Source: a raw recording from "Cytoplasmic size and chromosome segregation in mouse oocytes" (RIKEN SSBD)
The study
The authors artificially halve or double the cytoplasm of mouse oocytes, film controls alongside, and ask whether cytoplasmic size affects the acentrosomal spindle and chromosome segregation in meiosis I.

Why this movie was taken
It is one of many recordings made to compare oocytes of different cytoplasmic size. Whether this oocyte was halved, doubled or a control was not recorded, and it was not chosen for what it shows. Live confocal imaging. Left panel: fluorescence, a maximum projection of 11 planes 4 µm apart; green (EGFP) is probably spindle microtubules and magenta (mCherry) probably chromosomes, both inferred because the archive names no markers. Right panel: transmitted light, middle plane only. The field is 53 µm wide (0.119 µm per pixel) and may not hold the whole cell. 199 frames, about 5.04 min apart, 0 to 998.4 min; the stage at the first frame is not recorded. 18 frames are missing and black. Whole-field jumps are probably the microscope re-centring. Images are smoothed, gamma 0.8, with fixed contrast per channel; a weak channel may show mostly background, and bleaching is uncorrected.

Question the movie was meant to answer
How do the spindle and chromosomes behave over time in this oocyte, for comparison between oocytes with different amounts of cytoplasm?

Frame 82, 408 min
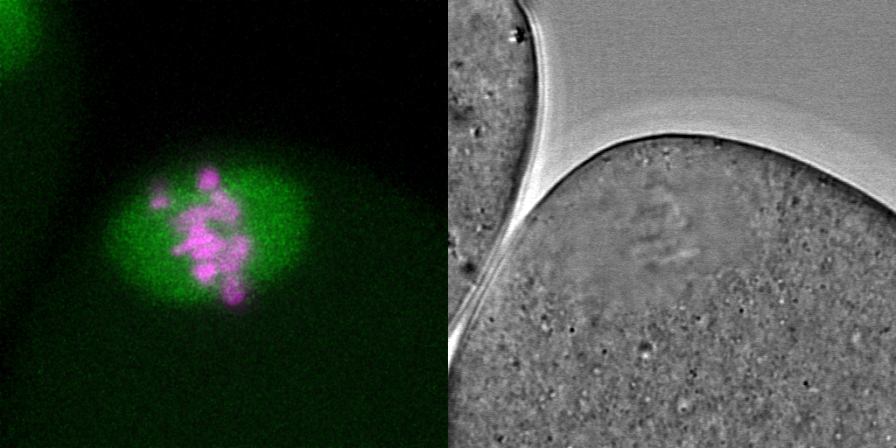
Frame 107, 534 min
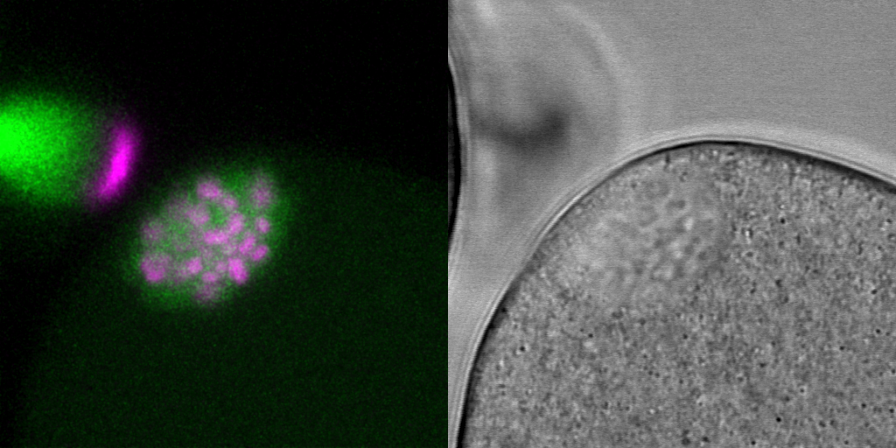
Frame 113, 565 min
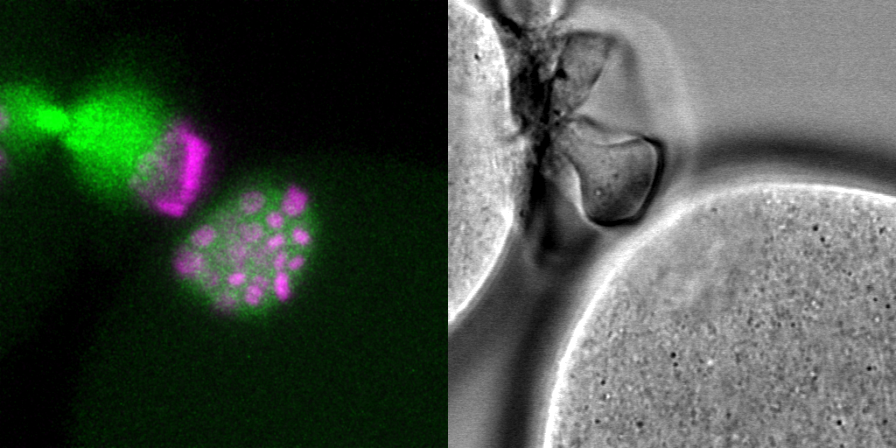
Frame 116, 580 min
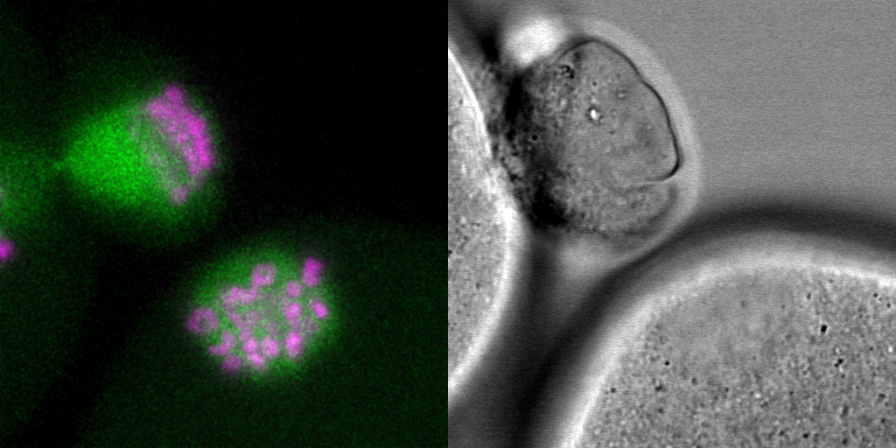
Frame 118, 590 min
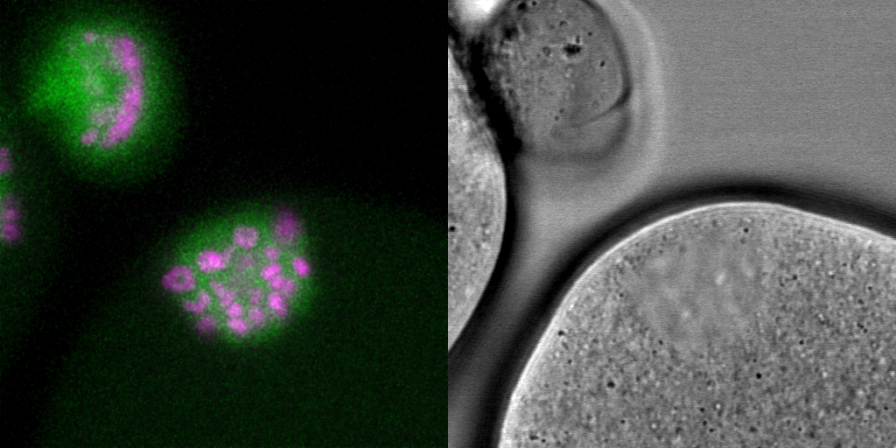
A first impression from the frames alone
Spindle stays roughly parallel to the cortex through the hold, and each chromosome set then has its own cortical lobe. Seen: the long axis is about parallel to the nearest cortex at 398-454 min. From 469 min the plate is pole-on while staying about 10 µm under an edge that can be in focus with it, so the axis is probably still tangential, now along the viewing direction. By 968-998 min the axis points more toward the surface. One lobe encloses the outer set and a second, chromosome-free, granular lobe swells next to the retained set. Established: chromosomes signal to the cortex through Ran-GTP. In anaphase II, a parallel mouse spindle puts both sets near the cortex before it rotates, whereas in meiosis I one pole usually leads toward the cortex. Inference: a failed or incomplete turn to radial in meiosis I may have left both sets close enough to provoke a protrusion, so the cell passed through a two-lobe, meiosis II-like symmetry breaking. The notes treat the lobe and the orientation separately. A pressure bleb is the main alternative.

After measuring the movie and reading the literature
Sideways first-division egg spindle raises two surface lobes
In this mouse egg cell the dividing spindle lay almost flat beneath the surface before it divided, and the surface then bulged twice, once around the chromosomes being expelled and once beside those being kept, which resembles the second division; one sister recording showed the same clearly and another only a small side bleb.

What is missing comes first: there is no z-stack, no actin, myosin or Cdc42 signal, and no oocyte with a radial spindle for contrast. The shapes below are seen; their cause is untested.

In this oocyte the first meiotic spindle settled just under the surface and lay along it. In sampled frames 50-98 its projected axis was 0-13° from the nearest cortical tangent. It then turned end-on to the viewer, with its centre about 9-10 µm from the edge. A spindle about 24 µm long cannot stand fully upright at that depth, so it probably stayed near tangential, but this is an inference. By frame 185 the axis was back in the image plane, 13-19° from tangent.

Anaphase began around frame 193. One bulge rose first and a second appeared by frame 195. By frames 197-199 the outer set sat inside one lobe, while a granular, chromosome-free lobe swelled beside the retained set. The axis had turned only about 17° when filming stopped, so the second lobe's fate is unknown.

Two other recordings reach anaphase. L34 repeats the finding: near-tangential spindle, two large lobes, a turn of about 70° in 25 min, the retained set moving from about 8 to 20 µm from the surface, and loss of its large lobe. L19 does not repeat it well. It furrowed at the midzone and made a small side bleb that persisted as an anucleate sphere. Large second lobes therefore occurred in 2 of 3 anaphases, and loss of the lobe in 1 of 2 that could be followed. All four movies had near-tangential projected spindles, so this was not a failed turn peculiar to one cell.

The order in L34 matches published anaphase II: two protrusions, midzone invagination, rotation, and collapse over the retained cluster (PMC8448345). Non-perpendicular cortical spindles in meiosis I are already published (PMC6168559). What I did not find in the text read is a retained-side lobe in meiosis I that is then lost.

Against separate signals from each chromosome set, a single bulge comes first in both the main movie and L34, and in L34 it sits opposite the midzone. A midzone furrow splitting one bulge therefore explains the shapes about as well. My automated attempt to place the lobes along the cortex failed, so that evidence is visual. Projection cannot have produced the lobes, which appear in single-plane transmitted light, but it could make an oblique spindle look tangential. The source paper's full text was not accessible; its abstract does not mention this.

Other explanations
1. Midzone furrow splits one broad bulge, with no separate signal from the retained set (about 40%, compatible with the geometry above). For: one bulge precedes two in main and L34; L19 furrows at the midzone before its bleb appears; local furrowing near the midzone is published (PMC6168559, PMC3179692). Against: the second lobe ends up beside the retained set.
2. Pressure bleb (about 20%; more likely for L19). For: wrinkled polar bodies; L19's small persistent anucleate sphere. Against, for the main movie: the lobe is large, granular, timed to separation and beside the retained set.
3. Culture or zona effect as sole cause (about 10%): no zona is evident in the field and polar bodies are large and folded, but this does not predict lobe position.
4. Projection or focus artefact as the source of the lobes (under 5%): they appear in single-plane transmitted light and in green background. Projection could, however, make an oblique spindle look tangential, and hides whether the retained set lies directly under the second lobe.

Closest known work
Nearest: PMC8448345 (opened, passages), anaphase II in mouse oocytes. Same: parallel spindle, midzone invagination, two protrusions above the two DNA clusters, rotation, collapse of the protrusion over the retained cluster; mechanism RhoA furrow plus Ran/Cdc42 attraction. Differs: meiosis II.
PMC6168559 (opened, section read): untreated meiosis I. Same: non-perpendicular cortical spindles at anaphase I (Fig. 8), midzone-to-cortex 7.1 µm (n = 14), local furrowing; if one pole anchors, it protrudes and divides asymmetrically (n = 13, Fig. 8f). It cites Elbaz 2010 (not opened) for a parallel meiosis I spindle that rotates after anaphase. Differs: most spindles were perpendicular, and the text read reports no second lobe by the retained set. Its movies were not seen.
PMC3179692 (opened, passages): meiosis II protrusion, unilateral midzone furrow and rotation.
PMC3690527 (opened, passages): Cdc42-GTP in both protrusions in anaphase II, but a single distinct cap in anaphase I.
PMC7341875 (opened, passages): meiosis I protrusions versus broad bulges; no retained-side lobe in the passages read.
LEFT AS NEW: only a retained-side lobe in meiosis I (2 of 3 anaphases) and its loss (1 oocyte).

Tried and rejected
Automated lobe-height profile: circle fits failed for main and L34 and missed visible lobes; only L19 fitted well (rms 0.16-0.37 µm in frames 93-98) and showed at most one peak, so its small bleb was not resolved either. In-plane angles in end-on frames 113-179: outline too round. Edge sharpness as a focus proxy: not decisive. The neighbouring oocyte in the main movie: folded polar body, early anaphase out of field or focus. L3 as a lobe control: no anaphase. Per-set distances use the projected silhouette, lobes included, and are not 3D distances.

